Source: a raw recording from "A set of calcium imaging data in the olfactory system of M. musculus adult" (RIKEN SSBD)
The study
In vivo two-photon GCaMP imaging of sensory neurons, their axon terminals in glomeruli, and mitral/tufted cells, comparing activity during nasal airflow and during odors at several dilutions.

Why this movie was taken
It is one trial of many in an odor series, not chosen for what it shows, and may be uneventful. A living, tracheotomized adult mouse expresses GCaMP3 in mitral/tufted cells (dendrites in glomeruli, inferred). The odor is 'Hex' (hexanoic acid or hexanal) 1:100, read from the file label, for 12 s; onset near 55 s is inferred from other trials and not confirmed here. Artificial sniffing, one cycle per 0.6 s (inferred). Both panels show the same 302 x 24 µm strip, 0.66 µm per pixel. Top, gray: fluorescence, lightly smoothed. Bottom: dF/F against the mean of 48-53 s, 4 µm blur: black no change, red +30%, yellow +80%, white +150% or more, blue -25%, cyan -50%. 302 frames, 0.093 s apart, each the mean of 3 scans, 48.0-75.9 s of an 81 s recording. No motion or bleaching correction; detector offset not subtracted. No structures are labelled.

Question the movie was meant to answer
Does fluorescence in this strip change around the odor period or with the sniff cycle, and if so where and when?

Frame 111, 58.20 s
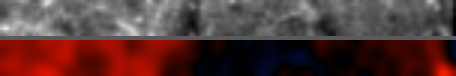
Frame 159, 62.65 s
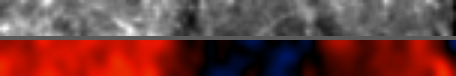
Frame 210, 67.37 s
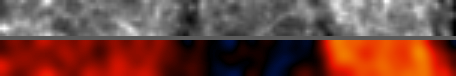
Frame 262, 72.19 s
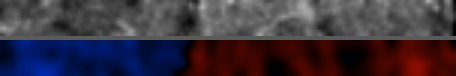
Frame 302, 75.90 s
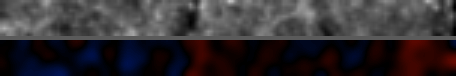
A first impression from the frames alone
Odor moves the far domain from trailing to leading the 125 µm domain within the sniff. By the earlier measurements, the faint pre-odor swing of the far domain trails the 125 µm domain by about 80 ms. Its odor swing leads by about 100 ms, and the lead disappears with odor, while the 125 µm domain itself shifts only 10-30 ms. Stronger input is expected to bring firing earlier in the sniff, but here the advance affects one neighbour and follows the slowly growing response. Relative timing between two glomeruli therefore changes during one constant exposure. The pre-odor swing is only about 2 points, so the starting phase is the weak part of the claim.

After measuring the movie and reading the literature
Odor flips sniff timing between neighboring smell-bulb regions
In four of four repeats of one odor, evidently all in one mouse, one region of the smell-processing bulb (probably one glomerulus) switched from peaking after a nearby region in each artificial sniff to peaking before it, and fell behind again once the odor ended although its signal was still high; the starting lag was above noise in three of the four.

Not tested first: there is no airflow trace, no-odor control, second odor, second animal or manipulation, so cause and mechanism are open. The probable source paper could not be read.

The strip crosses three domains and a fast structure at the right edge. The left domain (0-125 µm) swings with every artificial sniff. The far domain climbs slowly through the exposure and surges when the odor ends.

The claim is that odor turns the far domain from a follower of the left domain into a leader. In 4 of 4 movies the pre-odor swing trails by 63-139 ms, the late-odor swing leads by 97-142 ms, and the limits do not overlap. After odor it trails again by 144-205 ms. Shifting the epoch edges keeps every sign.

The starting lag is the weak part. Its swing is only 0.5-1.2 points, below noise maximum in one movie. Its phase grades between those of neighboring structures, as bleed would give, but bleed needs middle-domain weights that fall several-fold between pre- and post-odor. If the two domains had very different indicator kinetics, the starting lag could be near zero in two movies; the change with odor would remain. The lag after odor is too large for bleed, though it rests on about four variable sniffs per movie.

The first reader proposed that the advance follows the growing response. At the same mean fluorescence the far domain leads during odor and lags after it, 4 of 4, so response size alone does not set phase. Growth within odor is less secure: it vanishes in the main movie after subtracting the pre-odor vector, and the early swing resembles the edge structure. That structure also advances, so more than one region is affected. Simulated saturation, ramps and activity-dependent decay moved phase at most 27 ms. Scan averaging and blur act on both domains alike.

The simplest account is an early odor-driven input and a late sniff-locked one that dominates without odor; that is inference. Earlier rise and earlier fall both contribute, so growing inhibition is possible. A shift near half of the 602 ms cycle has no certain direction.

The core effect is known. The nearest paper I opened, PMC7378796, reports graded mitral advance with firing rate, and Iwata et al. 2017 is described as showing odor shifts of airflow phase. What is left as possibly new is the return to a lag after odor during a still large signal, in one domain pair of evidently one mouse; I did not find it in the passages read.

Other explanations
1. Optical bleed sets the pre-odor phase: about 30%. For: the far phase grades between the middle domain (-200 to -240 ms) and the edge (about 0): -128 at 219 µm, -94 at 251, -22 at 277; and a sum of middle and left fits the pre-odor vector exactly. Against: the fit needs a middle weight of 1.23, 1.41, 0.69, 0.60 before odor but 0.31, 0.16, 0.16, 0.22 late after it, and fixed optics should give a fixed weight. Amplitude is lowest at the border (0.33 at 214 µm) and higher inside (0.97 at 251), although cancellation could give that. After odor the weights would have to be 0.82-3.72, so the post-odor lag is not bleed.

2. A fixed early odor phase plus a weak fixed late vector, or edge bleed early in odor, gives an apparent growing lead: about 40% for the growth only. Residual after subtraction: main 110-113-100; others 75-102-145, 89-90-130, 62-83-119.

3. Indicator kinetics, saturation or ramp: about 5% for the reversal. A shared linear filter leaves -63/+97/-144 and the other movies essentially unchanged. Different time constants in the two domains offset all epochs together: at 0.1 vs 1.0 s the pre-odor lag falls to 0, -2, -25, -75, but the pre-to-late change stays at about 160-275 ms. Activity-dependent decay and saturation with fixed burst phase moved the fit at most 27 ms. So the absolute lag before odor depends on equal kinetics; the change does not.

4. Detrending leakage at odor off: under 5%. Envelope-only fits give at most 0.4 points against 3-8.

5. Motion: under 5% for the odor and post-odor swings. Sniff-rate shift of the gray image is at most 0.12 px; slow drift 0.5-1.4 px. It was not excluded as part of the 0.5-1.2 point pre-odor swing.

6. Truncation of late firing by growing inhibition: about 35% as a contributor. The fall moves earlier from 94-130 to 28-59 ms; the rise also moves earlier, by 12 ms in main and 54-132 ms in the others.

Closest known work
Nearest paper opened: PMC7378796. Same: putative mitral cells fire earlier in the sniff with odor, graded with firing rate (268.6 to 206.7 ms), while tufted cells hardly move. Differs: patch recordings of single cells, not two domains followed through one long exposure and after it. Left as new: the return to a lag after odor at a response level that goes with a lead during odor.

PMC12506969 (opened): summarizes Iwata 2017 (not opened, no PMC id found). Same: odor shifts the phase of airflow-driven mitral/tufted oscillations. Unknown: the post-odor reversal.

PMC8059884 (opened): slowly facilitating inhalation-coupled glutamate signals, hexanoic acid an example, and latency differences between glomeruli consistent across inhalations. No phase reversal in passages read.

PMC4672005 (opened): mitral/tufted latency against concentration and adaptation; relative phase of glomeruli not treated in passages read.

PMC6597857 and PMC3610170 (opened): inhalation-linked dynamics and sniff-predicted calcium signals; no odor-off phase reversal in passages read.

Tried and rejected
Rejected as the cause of the reversal: display scaling and saturation, choice of epoch edges and polynomial order, envelope leakage, indicator nonlinearity and activity-dependent decay, linear deconvolution with equal or unequal time constants, motion.

Rejected as a reading: that the lead tracks response size in general (opposite signs at matched mean), and that only one neighbour advances (the edge structure advances too).

Not rejected: partial bleed before odor and early in odor; apparent growth from vector addition; truncation by inhibition.

Effect of processing: the movie averages 3 scans per frame, is blurred by 4 µm and excerpts 48-75.9 s. The averaging and the projection treat both domains alike and cannot by themselves reverse their relative phase (inference). The 4 µm blur is far smaller than the 90 µm between the left and far domains. A check failed (import error).

